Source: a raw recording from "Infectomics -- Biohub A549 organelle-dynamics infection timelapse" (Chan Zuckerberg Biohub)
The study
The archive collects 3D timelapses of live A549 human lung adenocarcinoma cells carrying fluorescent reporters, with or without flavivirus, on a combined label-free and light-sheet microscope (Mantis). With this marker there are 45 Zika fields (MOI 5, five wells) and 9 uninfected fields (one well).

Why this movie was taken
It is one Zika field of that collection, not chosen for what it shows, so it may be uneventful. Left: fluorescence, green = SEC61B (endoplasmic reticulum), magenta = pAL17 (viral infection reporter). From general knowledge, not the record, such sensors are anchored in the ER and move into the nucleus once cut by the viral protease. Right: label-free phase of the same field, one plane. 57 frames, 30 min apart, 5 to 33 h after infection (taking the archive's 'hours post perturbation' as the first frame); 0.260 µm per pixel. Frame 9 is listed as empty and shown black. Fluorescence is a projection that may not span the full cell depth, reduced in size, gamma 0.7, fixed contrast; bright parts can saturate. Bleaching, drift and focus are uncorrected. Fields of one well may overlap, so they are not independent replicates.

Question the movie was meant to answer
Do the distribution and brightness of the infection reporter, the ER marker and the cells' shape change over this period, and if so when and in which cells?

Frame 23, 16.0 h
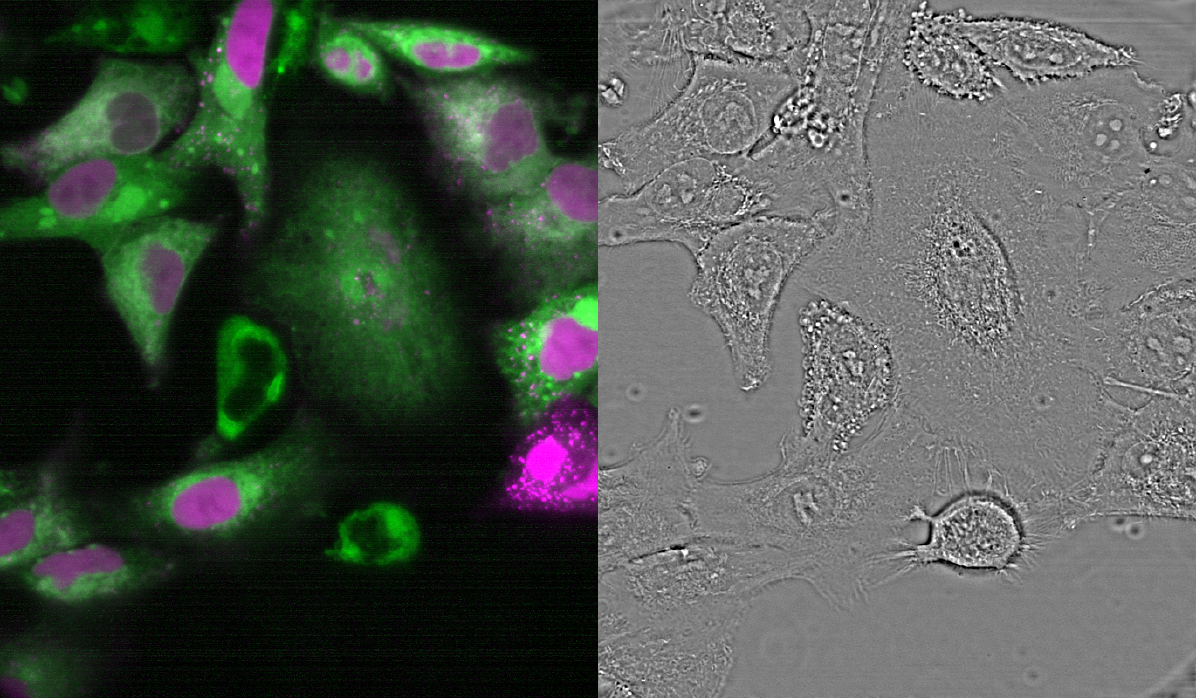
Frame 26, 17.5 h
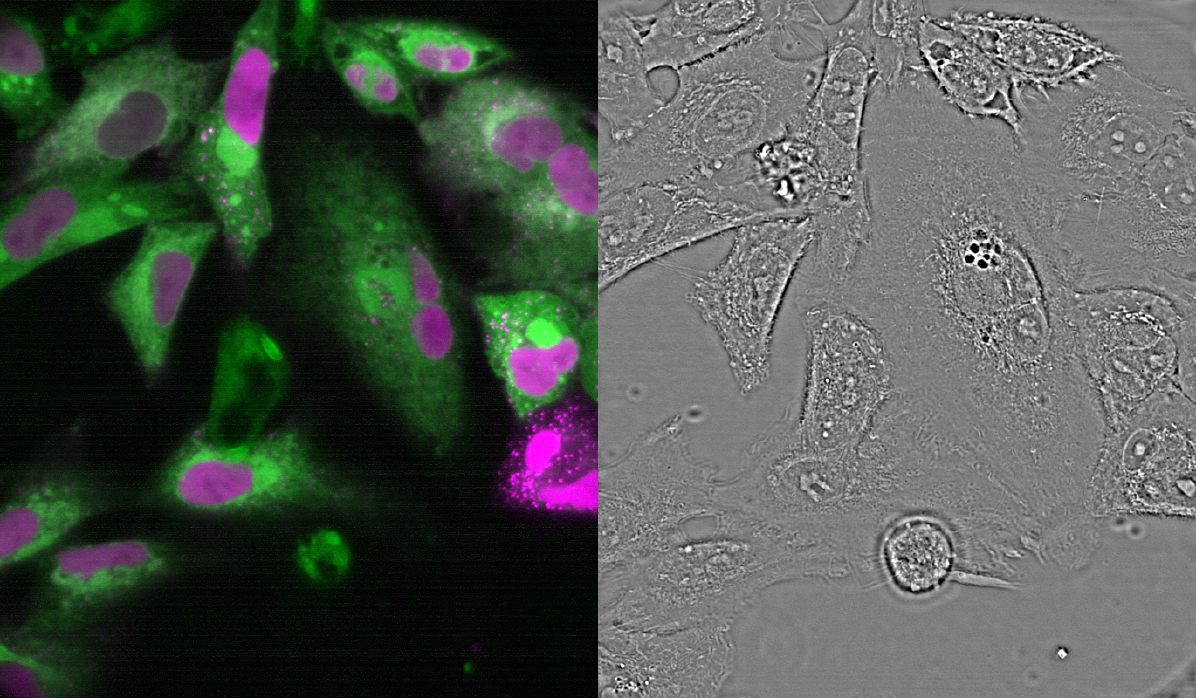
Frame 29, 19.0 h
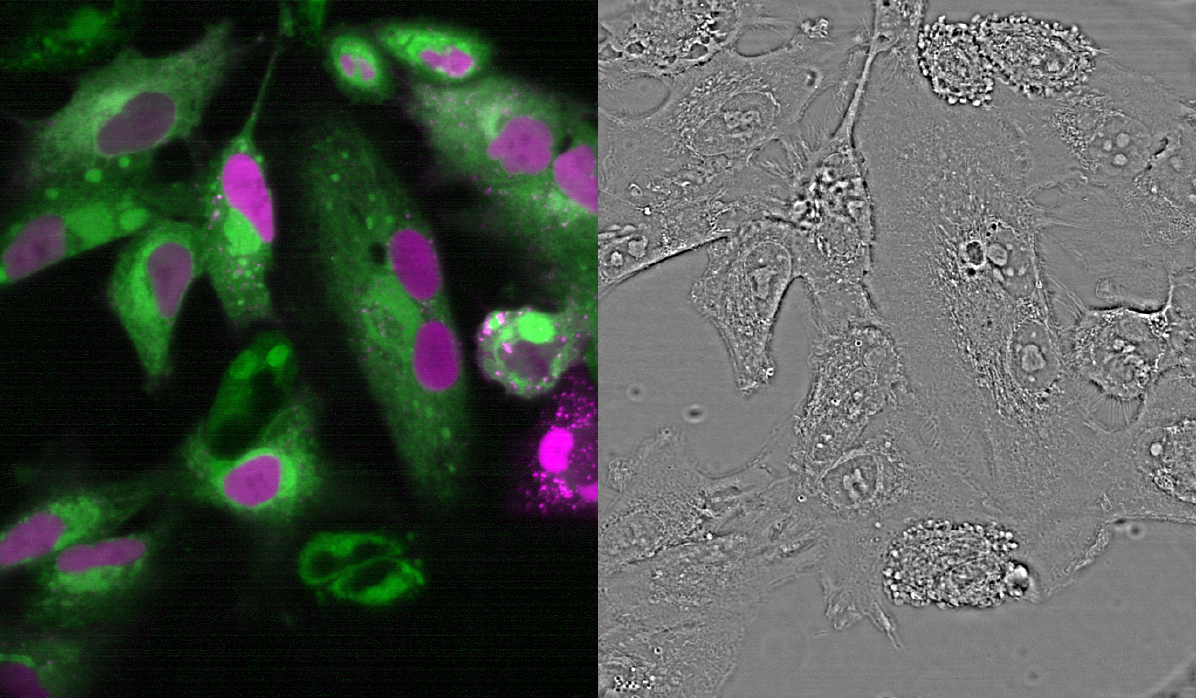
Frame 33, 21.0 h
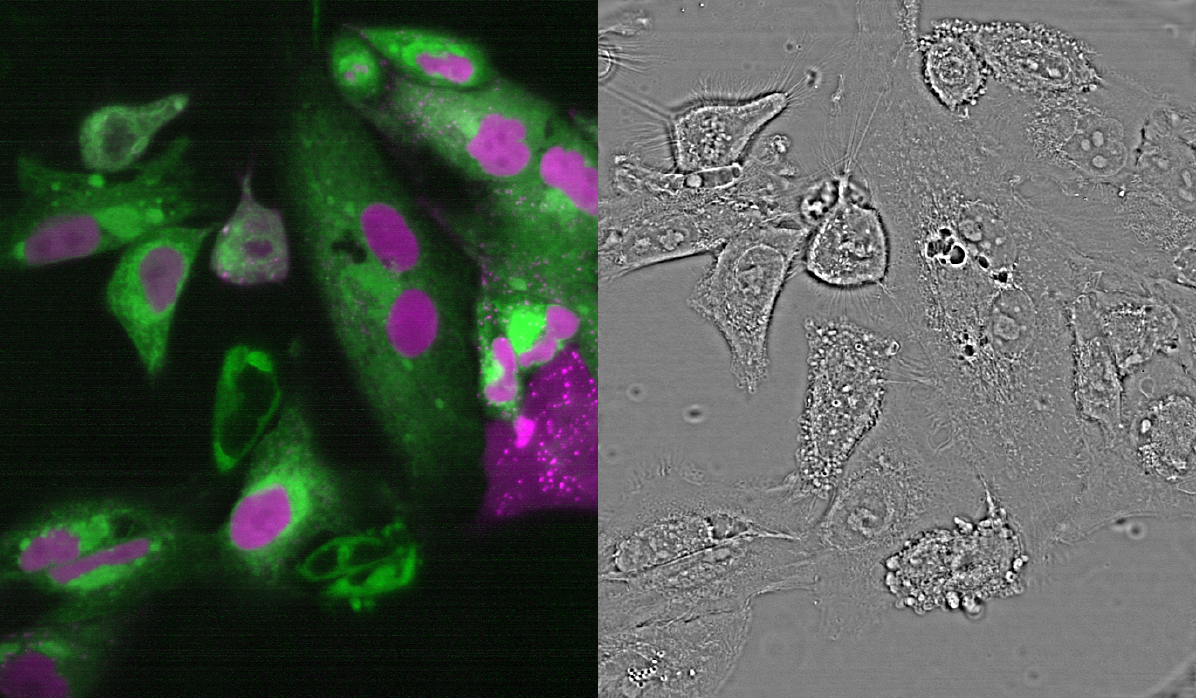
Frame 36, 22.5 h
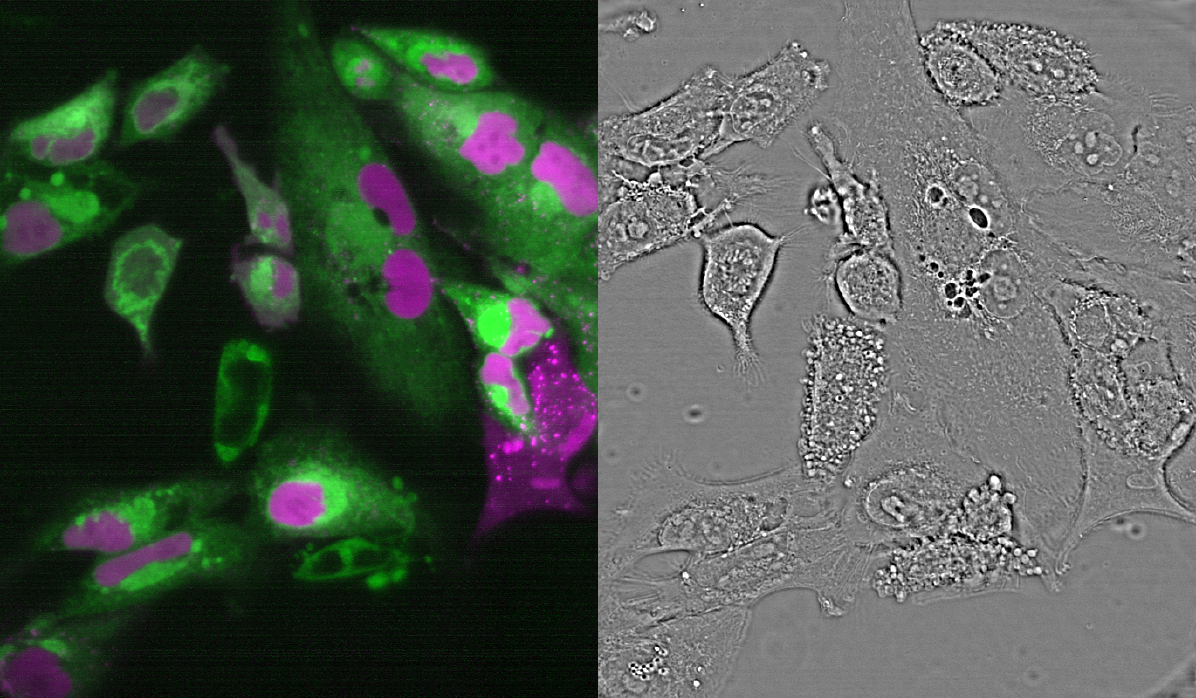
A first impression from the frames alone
A dense SEC61B mass is still compact when nuclear sensor spills out, then reappears unequally in the two daughters. Seen: the mother has a rounded, sharply bounded SEC61B mass against a bent nucleus at 17-18.5 h. At 19 h the cell is round and pAL17 has left the nucleus, yet the mass is still compact. By my earlier notes no distinct mass shows during constriction at 19.5 h. By 20 h both daughters have one, clearly larger in the upper daughter, and the size difference persists to about 25 h. Inference: the mass may survive envelope breakdown and be partitioned unequally, rather than dissolve and re-form from nothing. If it is a viral replication compartment, sisters would start with different viral loads. Re-formation at different rates, or a mass leaving the imaged depth for one frame, fits too. A 30 min interval cannot separate these.

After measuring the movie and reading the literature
Infected cells pass their ER mass to one daughter
In five dividing cells from Zika-infected wells, a dense lump of endoplasmic reticulum beside the nucleus was still there after the nucleus opened, and afterwards one daughter held most or all of it.

Missing first: there is no viral marker, no z stack and no sampling faster than 30 min, and sister ratios were not measured in mass-free or uninfected divisions. What follows is limited to five cells.

Many cells in the Zika wells gather endoplasmic reticulum into a dense mass that indents the nucleus. It resembles the published main replication compartment (PMC10754076). The question is what happens to it when the cell divides.

The reported sequence is there. At 19.0 h the sensor fills the assigned cell while the mass remains sharply bounded. At 19.5 h the cell constricts and no mass is seen. At 20.0 h the daughters hold 84 and 19 µm2, against 94 before, and they stay unequal to 25 h. The gap may be depth, since regional ER signal also falls by about 44% and then returns, but this cell alone cannot separate persistence from re-formation.

Four further divisions were scored. A second A3 cell keeps a compact mass after the sensor disperses (109 µm2), shows none for two frames while round, and then has 120 µm2 in one daughter and no recognisable mass in the other. In B2 the mass is visible in every frame: 92 and 86 µm2 in the rounded cell, 48 at cytokinesis, 91 in one daughter. In A4 it shrinks from 54 to 18 µm2 but stays visible and is then found in one daughter. In B4 it spreads in mid-division and recompacts mainly in one daughter.

So 5 of 5 are mostly one-sided, 2 of 5 are followed without a gap, and 2 of 5 sisters clearly start with none. Evidence the other way: every mass shrinks, fades or is lost for at least one frame, and the B2 sister builds up to 24 µm2 within about two hours, so some re-formation occurs. Projection depth and saturation can distort sizes, particularly in round cells; they explain a continuous, one-sided case such as B2 less well.

The best reading is a cohesive ER body that at least partly survives nuclear opening and is inherited mainly by one daughter. The cause is untested. Aggresomes behave similarly, beside one spindle pole (PMC1750924), but no centrosome is visible here. Whether the mass holds replicating virus, and whether sisters differ in viral load or fate, is also untested; nuclear sensor is similar in two pairs. The uninfected field shows no such mass by eye, but the automatic count could not confirm this.

No source paper exists, and searches found no flavivirus compartment followed through mitosis. Full z stacks with dsRNA labelling would decide.

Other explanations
1. Full dissolution and independent re-formation (about 15%). For: absence in frame 30 and in frames 34-35 of the second A3 cell; spreading in B4; the A4 mass down to 18 µm2; 49 to 120 µm2 in 30 min in the second A3 daughter; new mass in the B2 sister. Against: B2 and A4 are followed in every frame, and B2 regains its mother's size in one daughter within 30 min of cytokinesis. In the A3 pair themselves it cannot be excluded.
2. Projection depth. Probably explains part of the gaps, since rounded cells lose whole-cell signal. It could also bias sister sizes while cells are round; less likely as the whole cause because the assigned pair stays unequal for 5 h after flattening. Not testable without z stacks.
3. Ordinary unequal ER between sisters, independent of a mass. Sister ratios in mass-free divisions were viewed but not measured. Cells without a mass show small scattered SEC61B patches in mitosis and no large compact mass at once in daughters, by eye.
4. SEC61B overexpression bodies. Not excluded: no viral marker, only one control opened, and some bright green cells without nuclear sensor carry odd bodies. Against: the five scored cells all have nuclear sensor, and the control shows no such masses by eye.
5. Different viral load or fate of sisters: untested. Nuclear sensor is similar in two pairs (B2 0.55 and 0.48; A4 0.19 and 0.16).

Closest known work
Nearest for the structure: PMC10754076 (opened, matching passages only). Zika and dengue concentrate ER in perinuclear main replication compartments with NS proteins and dsRNA, 50-300 µm2, in >80% of infected HeLa-type cultures at 32 h. Same: place, ER content, size range. Differs: the passages returned contain nothing on dividing cells; the whole paper and its supplements were not read.
Nearest for the inheritance: PMC1750924 (opened, matching passages). Aggresomes pass through mitosis beside one spindle pole into one daughter. Same: one large juxtanuclear inclusion, one-sided inheritance. Differs: protein aggregate, no virus, not an ER body.
Abstract only: PMC13337110 (mitotic ER redistribution for symmetric inheritance), PMC9640912 (live ER and protease reporter in dengue), PMC5180086 (Zika and abnormal mitosis).
Left as new: a flavivirus-associated ER mass followed through division to a one-sided outcome; no such report in checks, which cover openly licensed abstracts only.

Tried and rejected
A first search for vanishing nuclei missed both known A3 divisions, so its negatives were discarded. A second, based on the fall in nuclear sensor, recovered both and found B2, A4 and B4; it also flags deaths and moving cells, so candidates used were checked by eye. It is biased to cells with strong nuclear sensor away from edges, and frame-28 candidates in B2 and B4 were not viewed, so 5 is not a full count. A blob census was unspecific (control 0-8 per frame, infected 2-17) and was dropped; it therefore does not prove absence in the control. A B2 cell at frame 36 has a compact mass with cytoplasmic sensor but its mother and sister are out of the crop: not scored. In the assigned pair the two nuclei merged in segmentation, so their sensor was not compared. The earlier draft compared 3150 with 1232 for the frame-30 gap; these covered different areas, and 1777 is the like-for-like figure.

